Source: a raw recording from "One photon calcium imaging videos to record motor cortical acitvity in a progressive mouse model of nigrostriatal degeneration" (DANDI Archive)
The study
MitoPark mice, which progressively lose nigrostriatal dopamine neurons, and control mice are imaged repeatedly at several ages during a reach-to-grasp task, to follow primary motor cortex (M1) activity and skilled movement as striatal dopamine declines.

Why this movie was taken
It is one of many recordings in that longitudinal series, not chosen for what it shows, and may be uneventful. MitoPark mouse ncb1841, 20-week age point, freely moving; no reach times are given. AAV9-CaMKII-GCaMP6f labels excitatory neurons (brighter when calcium rises as a neuron fires); cells are listed as layer 5 intratelencephalic. M1 is seen from the side through a prism lens with a head-mounted one-photon microscope at 20 Hz. Left: fluorescence with out-of-focus glow; any blood vessels look dark. Right: same field, dF/F minus its 25 px blur, zeroed at each pixel's 25th percentile, -0.2% (black) to +3.0% (white); active neurons appear as bright spots, but vessel edges can show with motion or width changes. Field-wide changes are removed on the right. Excerpt of raw frames 18929-20125 of 28888, 7 averaged per frame (about 0.35 s), 0 to 59.45 s, 171 frames; brief events are smoothed. No motion or bleaching correction. Scale not recorded; view may be rotated or mirrored.

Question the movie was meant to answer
Which spots in the M1 field change in brightness during the session, when, and how often, at this age point?

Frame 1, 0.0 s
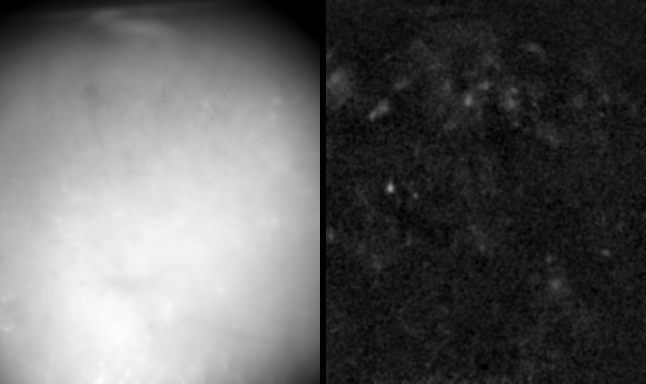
These are excitatory neurons of primary motor cortex, listed as layer 5 intratelencephalic cells, which send axons to other cortical areas and to the striatum of both hemispheres. When such a cell fires, calcium enters through voltage-gated channels and binds GCaMP6f, whose fluorescence then outlasts the spikes by some hundreds of milliseconds, so each spot reports recent firing rather than single spikes. In MitoPark mice, loss of the mitochondrial factor Tfam from dopamine neurons gradually kills the nigrostriatal input. From other work, striatal dopamine is already well depleted by 20 weeks, which could alter M1 both through basal ganglia–thalamus loops and through loss of dopamine fibres in cortex itself. The recording asks which cells fire, when and how often; one animal without reach times cannot isolate the dopamine effect.

At the start, activity is sparse. One compact cell is clearly above its own baseline, with a weaker small neighbour, while a loose group toward the dim margin of the field shows modest calcium elevation. Broader, softer patches there are probably deeper, out-of-focus cells or neuropil. Most of the tissue is near baseline, although the raw view glows strongly from resting and out-of-focus indicator, so raw brightness does not indicate firing.

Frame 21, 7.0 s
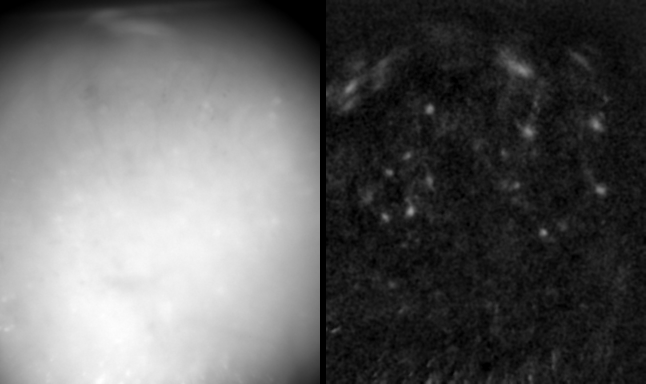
Firing passes from cell to cell, and more cells are active together by the end. The first bright neuron fades within about 2 s, while its weak neighbour brightens near 2.4-2.8 s and then dims too. Two cells near the dim margin light up between 3.9 and 4.5 s. One is dark again by 5.9 s, but the other peaks near 4.9 s and stays raised through 7.0 s; a third, mid-field cell joins it by 5.2 s. Because GCaMP6f decays within hundreds of milliseconds, the long-lasting cells probably kept spiking, whereas the brief ones probably fired short bursts.

Recruitment then builds from about 6.0 s, and at 7.0 s roughly ten compact cells scattered across the upper and middle field are above baseline together. Shared cortical or thalamic drive, perhaps around a movement, could recruit them, but chance overlap is also possible. Streaks along the deepest-glowing edge suggest tissue displacement now, yet similar streaks at 1.0 s came with few active cells.

The elongated bands toward the dim margin brighten and fade on their own time courses and follow displacement only weakly, so they are probably out-of-focus active cells drawn out near the edge of the lens, although slow vessel changes could contribute.

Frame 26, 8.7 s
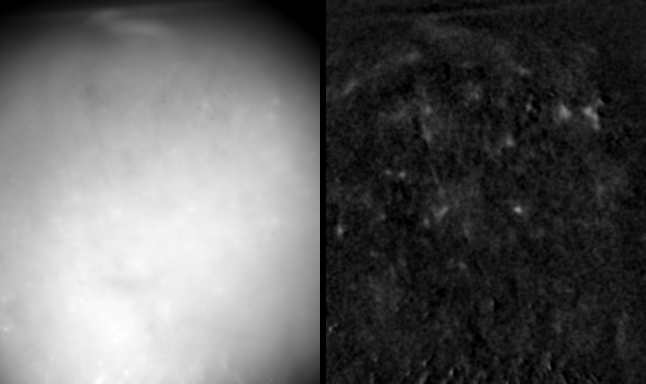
The shared bout of firing ends gradually, and a smaller, different set of neurons takes over. Most cells raised at 7.0 s stay visible through 7.7 s and weaken at 8.0 s; by 8.4 s the typical one has lost about half its signal, some are nearly at baseline and others are still clearly raised. Staggered fading over more than a second suggests that spiking tapered off cell by cell as calcium was cleared. Streaking at the deepest-glowing edge nearly vanishes at 7.7 s while these cells remain bright, which supports real calcium signals over displacement.

Meanwhile one cell peaks near 8.0 s, another in mid-field rises at 8.4 s and holds at 8.7 s, and a third near the margin brightens by 8.7 s. Its neighbour, active since 7.0 s, now has dark flanks, so displacement probably contributes there.

A thin line running from a roughly triangular patch toward the dim margin appears at 8.4 s and sharpens. It could be a pyramidal cell and its apical dendrite filling with calcium, but it lies along a faint dark stripe in the raw view, probably a vessel, and sharpens as the tissue shifts sideways, so a displaced vessel edge is more likely.

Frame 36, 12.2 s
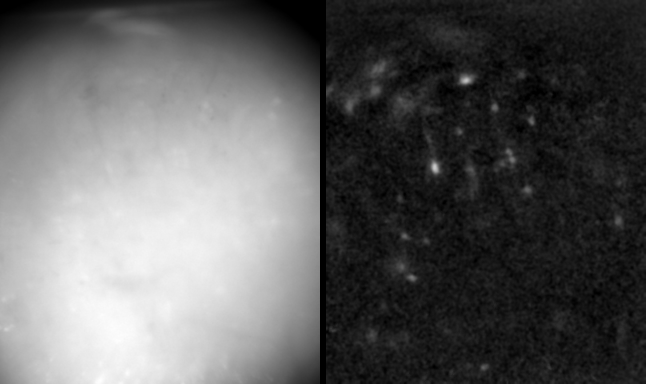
Firing keeps moving through the M1 population rather than settling in a fixed group. Between 9.4 and 10.5 s, several scattered cells are modestly active with changing membership, then most are near baseline by 11.2 s. One neuron near the dim margin stands out: it is soft at 9.8 s, compact by 11.2 s, peaks near 11.5 s and is still bright at 12.2 s. That is too long for indicator decay alone, so it probably kept spiking. Two mid-field cells rise more briefly around 11.2 and 11.5 s.

By 12.2 s another neuron becomes one of the brightest, with a thin process leading toward the dim margin. This could be calcium in a soma and its apical dendrite, which would place the pial surface that way. However, the process lies along the same dark stripe as the line seen from 8.4 s, and that line was visible while the tissue was shifted and this soma was quiet. A vessel edge therefore probably contributes, and a dendrite is possible but unproven. The marginal bands now separate into soft patches, as expected of out-of-focus cells.

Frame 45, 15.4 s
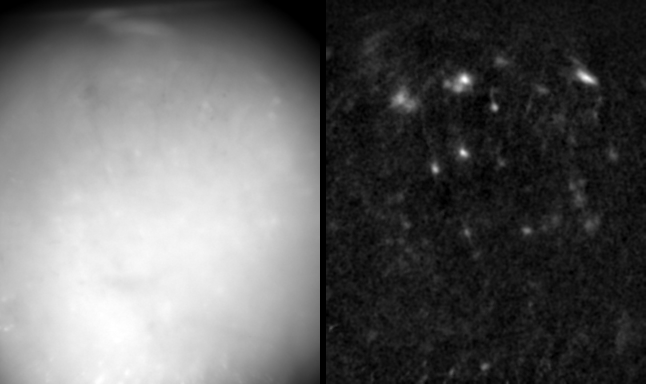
The neuron with the thin process fires in two bouts. Its soma dims until 12.9 s, rebounds by 13.6 s to become the brightest cell at 14.0-14.3 s, then declines by 15.4 s. Its process also fades at 12.9 s and returns, but the tissue shifts sideways and back in the same rhythm, and the process is still weak at 13.6 s when the soma is already bright. A vessel edge and a dendrite therefore cannot be separated for this cell.

Clearer cases are nearby. A mid-field neuron peaks near 12.9 s, and a thin line running from it toward the dim margin is lit from 12.6 to 13.3 s although the displacement reverses meanwhile. Another neuron, strongest around 14.3 s, has a short process toward the same margin that fades with its soma. These are probably apical dendrites filling with calcium as spikes back-propagate or the dendrite itself is excited, which suggests that the pia lies there.

Firing continues to shift: another mid-field cell rises from 14.3 s to 15.4 s, and the long-active marginal cell weakens, then brightens again alongside a neighbour. The soft patch beside them builds over about 2 s, probably sustained firing in out-of-focus cells. An elongated marginal signal grows from 13.3 s; it could be active cells or a slowly changing vessel edge.

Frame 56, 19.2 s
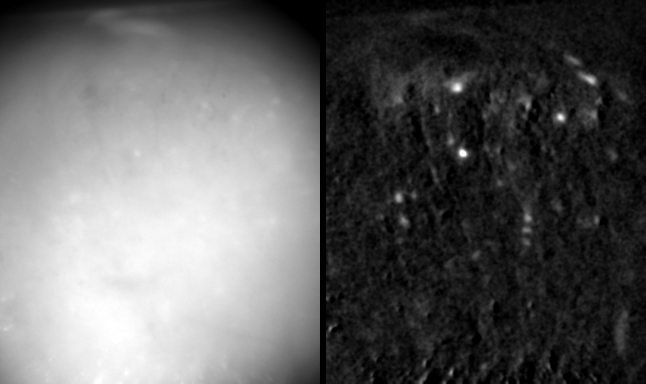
Activity narrows to a few strongly firing neurons while others drop out. The bright mid-field neuron stays raised throughout, dips near 16.8-17.5 s and peaks around 18.5 s. Four seconds far outlasts GCaMP6f decay, so it probably kept spiking at a varying rate. In the marginal pair, one neuron fades as its neighbour becomes the brighter by 17.5 s. The soft patch beside them wanes, and both cells with processes dim. Two neighbouring cells deeper in the field rise by 16.8 s and stay modestly active, and another neuron switches on from 17.5 s and is bright by 18.5 s.

From 17.8 s, streaks spread across the upper field and deep edge, indicating tissue displacement, perhaps as the animal moves. Thin lines now appear without lit somata, so a line alone cannot identify a dendrite. A cell bright at 18.5 s becomes part of a column of three spots at 19.2 s; stacked cells, a dendrite or local motion could explain this. The elongated marginal signal had peaked by 15.7 s with the tissue nearly in place, and becomes two aligned segments that dim as displacement grows. It does not follow the shift, so out-of-focus cells drawn out near the lens edge are more likely than a displaced vessel edge.

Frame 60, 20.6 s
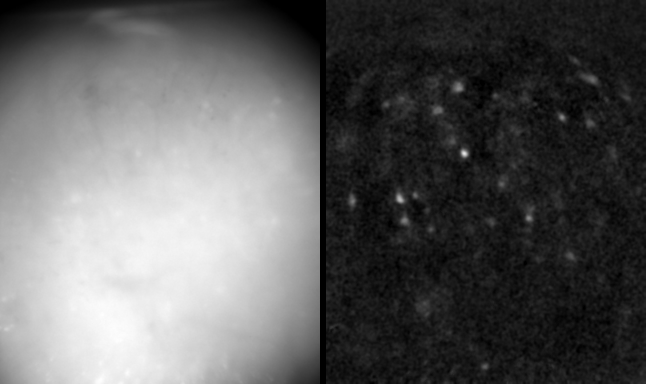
The tissue settles while several neurons keep firing, so calcium activity and displacement come apart here. Streaks weaken by 19.9 s and are nearly gone by 20.3 s, yet the bright mid-field neuron remains the strongest cell, now raised for over 5 s, probably by continued spiking. A bright cell near the dim margin and another toward the opposite flank decline gradually, suggesting slowing firing as calcium is cleared. One of the two neighbouring deeper cells instead strengthens slightly by 20.3 s. A neuron at the edge of the field switches on by 19.9 s and stays on, and another near the margin appears only at 20.6 s.

In the three-spot column, the top spot peaks near 19.9 s and outlasts the streaks, so it is probably a soma. The lower two fade by 20.6 s and could be cells, a dendrite or motion. The two aligned marginal segments keep dimming as the tissue settles, but they were already declining while displacement was growing, so this looks more like active cells falling quiet than a vessel edge returning to place.

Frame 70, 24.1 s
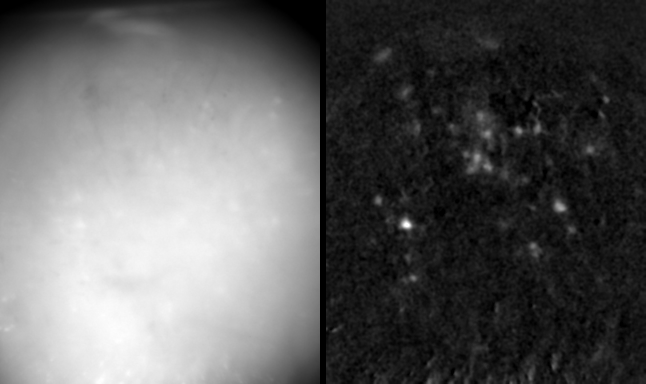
Firing hands over between neighbouring neurons, and a local group becomes active in mid-field. The long-active mid-field neuron weakens from 21.0 s, keeps a reduced signal at 22.4-23.1 s and is still fading toward baseline at 24.1 s, so its long bout tapers rather than stopping, while an adjacent cell lights up near 21.3 s. Of the two neighbouring deeper cells, the one strong at 20.6 s fades. Its partner brightens by 21.7 s, dips, then is the brightest cell by 24.1 s, so it probably spiked repeatedly.

By 23.1 s, several cells are active while deep-edge streaks are nearly absent, supporting real calcium signals. Two deeper cells are brightest at 23.1–23.4 s and then dim, while another rises from 23.4 s to 24.1 s. The mid-field group becomes a dense cluster with diffuse glow by 24.1 s, perhaps from shared local input, with neuropil or out-of-focus cells contributing.

Streaks return from 23.4 s, and thin branched lines beside the cluster probably mark shifting vessel edges, though dendrites remain possible. Soft marginal patches peak around 23.1–23.4 s; their source is uncertain.

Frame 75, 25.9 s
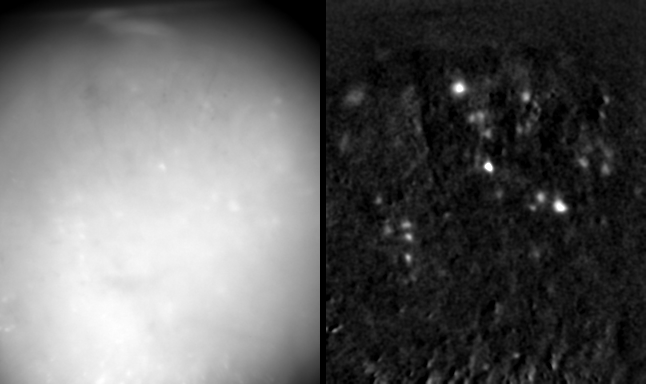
Firing strengthens into three dominant neurons as the mid-field group breaks up, with more cells joining around them. The group's diffuse glow is largely gone by 24.8 s, but one member sharpens from 24.5 s and stays among the brightest cells from 25.2 s. A neuron nearer the dim margin rises from a soft spot at 24.5 s to a compact, bright soma by 25.5 s, and a deeper cell active since 24.1 s strengthens by 25.5 s as a close neighbour joins. Calcium building over about a second suggests repeated spiking. The whole field steps sideways by nearly a pixel at 24.5 s and stays shifted, but these cells go on changing while the shift is almost steady, so real calcium is likely, although displacement may exaggerate how suddenly some spots appear.

The cell brightest at 24.1 s fades while spots stacked directly beneath it brighten. The two uppermost are visible together, favouring separate cells over one shifted cell, though a dendrite is possible.

A dark oblique band appears abruptly at 24.5 s along a faint dark line in the raw view, probably a vessel. Its onset with the streaks favours displacement over dilation. The branched lines persist with dark flanks, further favouring vessel edges.

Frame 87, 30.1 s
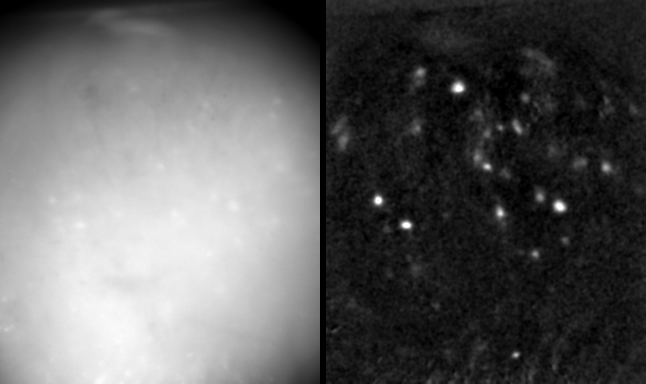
More neurons are active together than at any earlier time, with three firing persistently while the cells around them take turns. The neuron near the dim margin and the deeper cell stay bright throughout, over 4 s, so both probably spiked repeatedly. The mid-field neuron instead weakens from about 28.0 s as an adjacent cell briefly joins it.

Around 26.6-27.3 s, at least six cells peak almost together, from near the margin to well below mid-field, and decline over the next one to two seconds. Shared cortical or thalamic drive could recruit them, since they are far apart, although no behaviour is reported. Another deeper cell peaks near 28.0 s as these decline, and such staggered bouts do not require direct connections.

In the stacked group, the top neuron strengthens by 28.0 s and stays bright while the spots beneath it fade, which further favours separate cells over one cell and its dendrite. A nearby neuron switches on by 29.4 s, and another in mid-field rises by 30.1 s.

The tissue stays shifted sideways until about 29.0 s, so displacement may add to weaker spots, but the shift is steady while the cells rise and fall separately. As it returns by 29.4 s, the dark oblique band and branched lines largely disappear, supporting displaced vessel edges. A compact spot at the deep edge outlasts the streaks, so it is probably an active soma.

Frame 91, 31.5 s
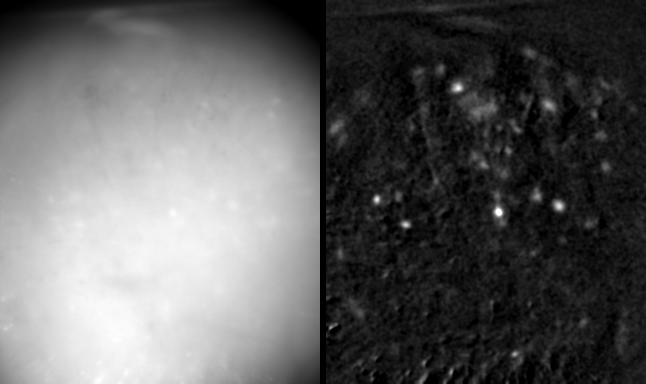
Activity shifts again: a mid-field neuron already raised at 30.1 s fires harder while several long-active neurons wane. It brightens over about a second to become the strongest cell by 31.5 s, when its soma also stands out in the raw view, so calcium is probably accumulating from repeated spikes. A faint spot appears on its marginal side from 30.8 s; it could be the proximal apical dendrite or a second cell.

The neuron near the dim margin and two cells toward one flank stay active but weaken, already by 31.1 s, which suggests slowing firing. Another neuron nearer the margin rises from 30.4 s and holds from 31.1 s.

A diffuse patch beside the bright marginal neuron builds from 30.4 s to 31.1 s and persists. Its growth continues as deep-edge streaks ease at 31.1 s, favouring out-of-focus cells or neuropil over displacement. Streaks strengthen at 31.5 s, so the new thin lines and the abrupt fading of a mid-field chain of spots are less certain as calcium changes.

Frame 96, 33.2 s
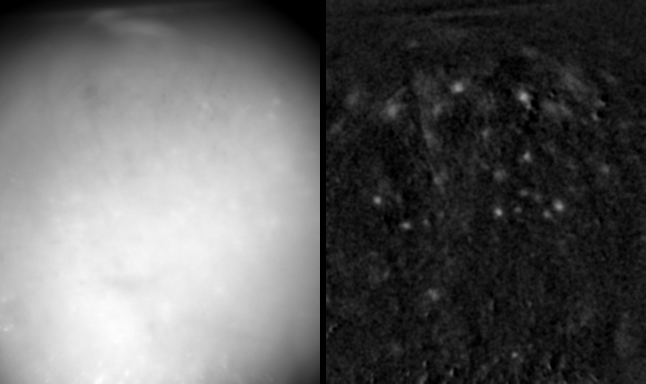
Firing in the previously dominant neurons runs down while a few other cells become active. The strongest mid-field neuron fades progressively from 31.8 s to 33.2 s, and the bright marginal neuron, two flank cells and a deeper cell also weaken but stay above baseline. This decline outlasts simple GCaMP6f decay and continues through the quiet tissue of 32.5–32.9 s, so spiking probably tapered rather than stopped. Waning shared drive could explain the overlap, but independent slowing is also possible.

A small neighbour of the mid-field neuron rises at 32.2 s, peaks near 32.5 s and fades, suggesting a brief burst. A deeper cell appears by 32.9 s with little streaking and holds. Two others brighten at 33.2 s; the one nearer the margin has dark flanks, so displacement may contribute.

The diffuse patch beside the marginal neuron largely disappears by 32.2 s as streaks ease, making its earlier attribution to out-of-focus cells or neuropil less secure. A thin oblique line returns with streaks at 33.2 s, favouring a vessel edge.

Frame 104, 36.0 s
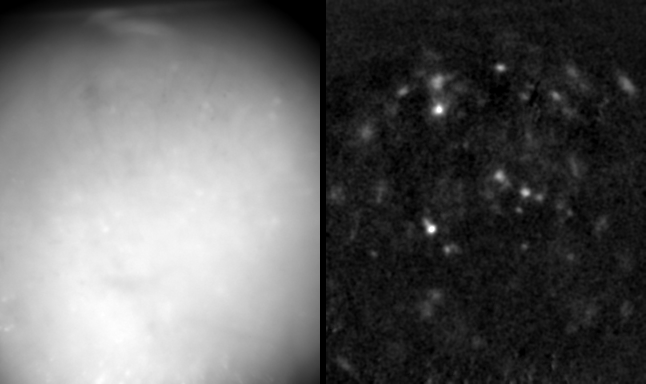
Firing passes to a new set of M1 neurons, and two become much the strongest by 36.0 s. The bright marginal neuron fades after 33.6 s, most of the earlier active cells wane, and one mid-field cell fires only briefly, around 34.3–35.0 s. A deeper neuron brightens by 34.3 s, holds through 35.0 s, then declines as a cell just marginal to it, near baseline at 35.0 s, is already bright at 35.7 s. This fast rise suggests a strong burst; a short extension toward the presumed pia could be its proximal apical dendrite or a neighbour.

The second dominant neuron, beneath a soft marginal patch, instead builds from 35.0 s to 36.0 s, so its spikes probably accumulated. Two adjacent mid-field cells strengthen alongside it, perhaps through shared drive.

As the tissue settles, the oblique line and its dark flank disappear by 36.0 s while these somata brighten, supporting a displaced vessel edge and genuine calcium rises. The soft patch also persists, favouring out-of-focus cells there.

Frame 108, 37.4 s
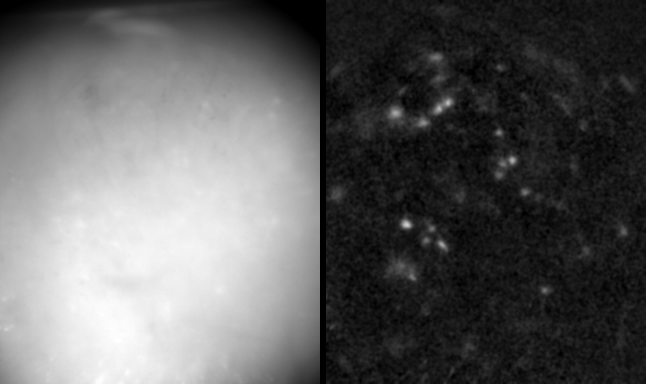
Firing moves from the two dominant neurons into small groups of their neighbours. The deeper dominant neuron dims steadily from 36.0 s to a faint spot by 37.1 s, a pace consistent with its burst ending and calcium being cleared from GCaMP6f. Its short extension fades with it, slightly favouring a proximal dendrite, though a neighbouring cell remains possible. The marginal dominant neuron stays bright until 36.7 s, then weakens as a touching neighbour rises to match it. Two more cells toward the flank appear by 37.1 s.

Around the fading deeper neuron, several compact cells are active by 37.1 s, one of which strengthens by 37.4 s, above a diffuse patch that is probably out-of-focus cells or neuropil. One mid-field neuron is active from 36.7 s and already weak by 37.4 s, probably a short burst, while another nearby rises from 37.1 s.

The deep-edge streaks of 36.7 s are nearly gone by 37.1 s as these groups emerge, which supports genuine calcium rises. Shared local input could recruit such neighbours, but coincidence cannot be excluded.

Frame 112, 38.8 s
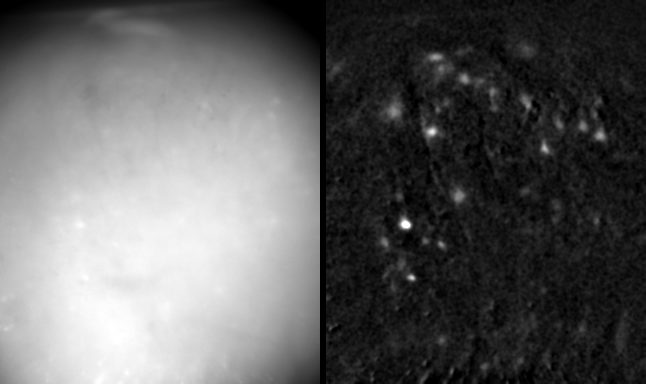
One deeper neuron, already rising at 37.4 s, pulls away from its neighbours. Its calcium climbs to make it the strongest cell by 38.1 s, and its soma stands out in the raw view by 38.5 s, probably through repeated spiking. An adjacent elongated cell peaks near 37.8 s and then dims, while a compact cell at the edge of the diffuse patch strengthens by 38.1 s, peaks near 38.5 s and outlasts the patch. These neighbours were therefore active together but did not follow one shared time course.

Elsewhere, the mid-field trio and most of the marginal chain fade, beginning by 37.8 s, before streaks return at 38.1 s, which favours falling calcium. A new neuron between mid-field and the dim margin is near baseline at 37.8 s, climbs steadily from 38.1 s and is the second brightest cell by 38.8 s, so spikes are probably accumulating there. A rounder mid-field cell rises at 37.8 s and holds. A cell toward the flank is also faintly visible then and builds to 38.8 s, so it is probably firing; others around it have dark flanks and may partly reflect displacement.

A line above the strongest soma appears at 38.5 s and largely vanishes while the soma stays bright, favouring a shifted vessel edge over its dendrite.

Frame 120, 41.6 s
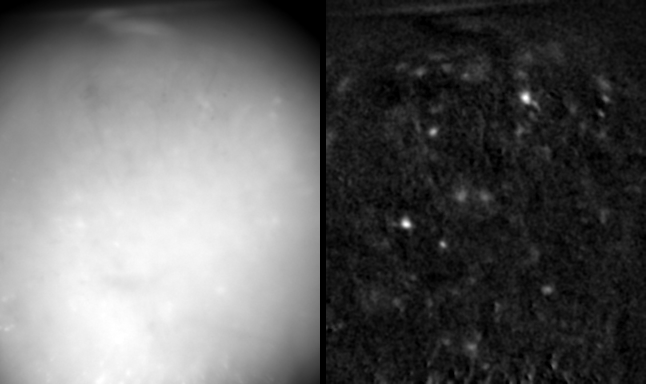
A neuron toward the flank fires a strong burst as the wider active group shrinks. It rises at 39.2 s, is among the brightest cells by 39.6 s, peaks near 40.2 s and then dims but remains lit at 41.6 s. It had already brightened near 26.9 and 33.2 s, so this is a repeated bout. Deep-edge streaks have largely gone at 40.2 s, so this is genuine calcium, although its dark flank at 38.8 s had left displacement possible. The slow decline suggests spiking tapered off. A short extension on its deeper side could be a basal dendrite, a neighbour or a shifted edge.

The neuron between mid-field and the dim margin that had been climbing since 38.1 s peaks near 39.9 s and fades through 41.6 s. The strongest deeper neuron stays bright beyond 40.6 s, now over 2 s, probably by repeated spiking. A touching neighbour joins it at 40.2–40.6 s, and the nearby elongated cell, dimmed since 37.8 s, fires again at 39.9–40.2 s before fading. Such brief overlap could reflect shared local input or chance.

Most other flank and marginal cells wane by 40.6 s. The rounder mid-field cell persists at a modest level; a partner becomes clear beside it at 41.6 s, and a separate deeper cell appears by 41.3 s.

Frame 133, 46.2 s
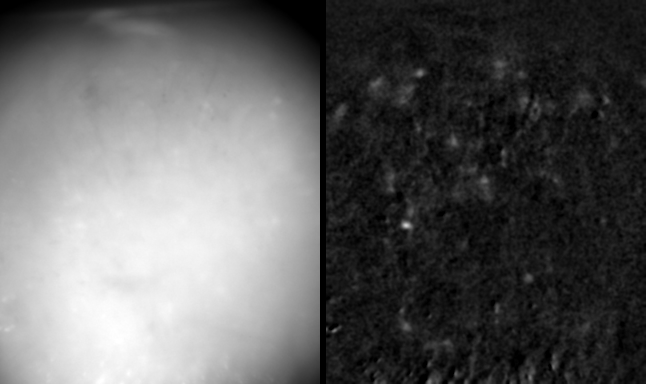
The long-active deeper neuron fires in renewed bouts while most of its companions fall quiet. Its calcium sinks by 43.0-44.1 s, rebounds to make it the strongest cell at 44.8 s, then declines but remains raised at 46.2 s. A rebound cannot come from indicator decay, so it probably resumed faster spiking. The flank neuron instead runs down from 41.6 s to 44.8 s, and the mid-field pair fades by 43.0 s.

A small mid-field group lights up by 44.1 s, led by one compact cell above two touching neighbours, and is mostly gone by 45.5 s. A marginal neuron then appears by 44.8 s beside a diffuse patch, probably out-of-focus cells, that weakens sooner than it does. Streaks are nearly absent at 44.1-44.8 s, supporting calcium rises. An elongated signal at the flank margin also appears then, so out-of-focus activity is plausible there, though slow vessel change remains possible.

Streaks return by 45.5 s, making the late mid-field glow and the ring near the former flank neuron uncertain.

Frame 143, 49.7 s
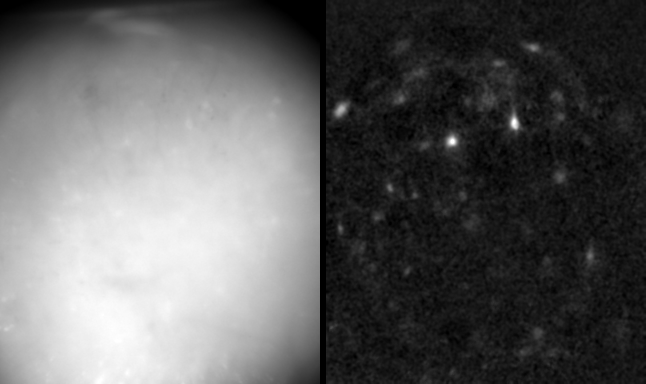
Firing moves from the long-active deeper neuron to new cells, and three become dominant. The deeper neuron runs down from 46.2 s and is nearly at baseline by 48.6 s, while a neighbour on its marginal side peaks around 47.2-47.9 s and then fades slowly. A mid-field neuron is modest at 47.9 s, bright by 48.6 s and still bright at 49.7 s, so it probably kept spiking after a fast onset. A flank-edge neuron shows similar timing, perhaps through shared drive or by chance.

The third neuron instead builds from 48.6 s to 49.7 s. Its soma tapers into a thin process toward the dim margin, and both are lit while the tissue is nearly still. This is probably an apical dendrite filling with calcium, which strengthens the case that the pia lies there.

Near the margin, one cell wanes after 47.9 s as another rises. The ring seen at 46.2 s largely disappears as streaks ease, favouring displacement there.

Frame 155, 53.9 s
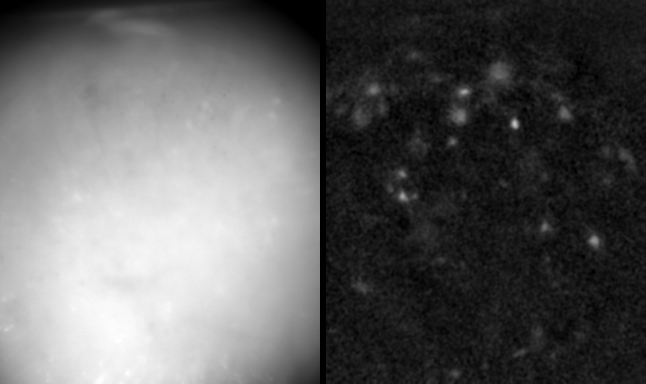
The three dominant neurons run down one after another, and a new scattered set fires in their place. The flank-edge neuron fades first and has lost about half its signal by 51.8 s, while the mid-field neuron dims steadily after 50.4 s. Their earlier similar onsets therefore led to different declines, which weakens the case for one shared drive. The neuron with the thin process is strongest around 50.4–51.1 s and still clearly raised at 53.9 s, so it probably kept spiking at a slowing rate. Its process persists to 52.5 s and is lost as the soma dims, further supporting an apical dendrite. A diffuse patch alongside builds and wanes with it, perhaps neuropil or out-of-focus cells.

Two deeper cells fire briefly, one toward the flank near 50.4 s and another around 52.5 s. From 53.2 s, two mid-field cells, a flank group and a deeper cell brighten, joined by a small mid-field cluster whose members had flickered earlier. Deep-edge streaks, present at 51.1–51.8 s, are nearly absent by then, favouring genuine calcium rises. The softer patches are probably out-of-focus cells.

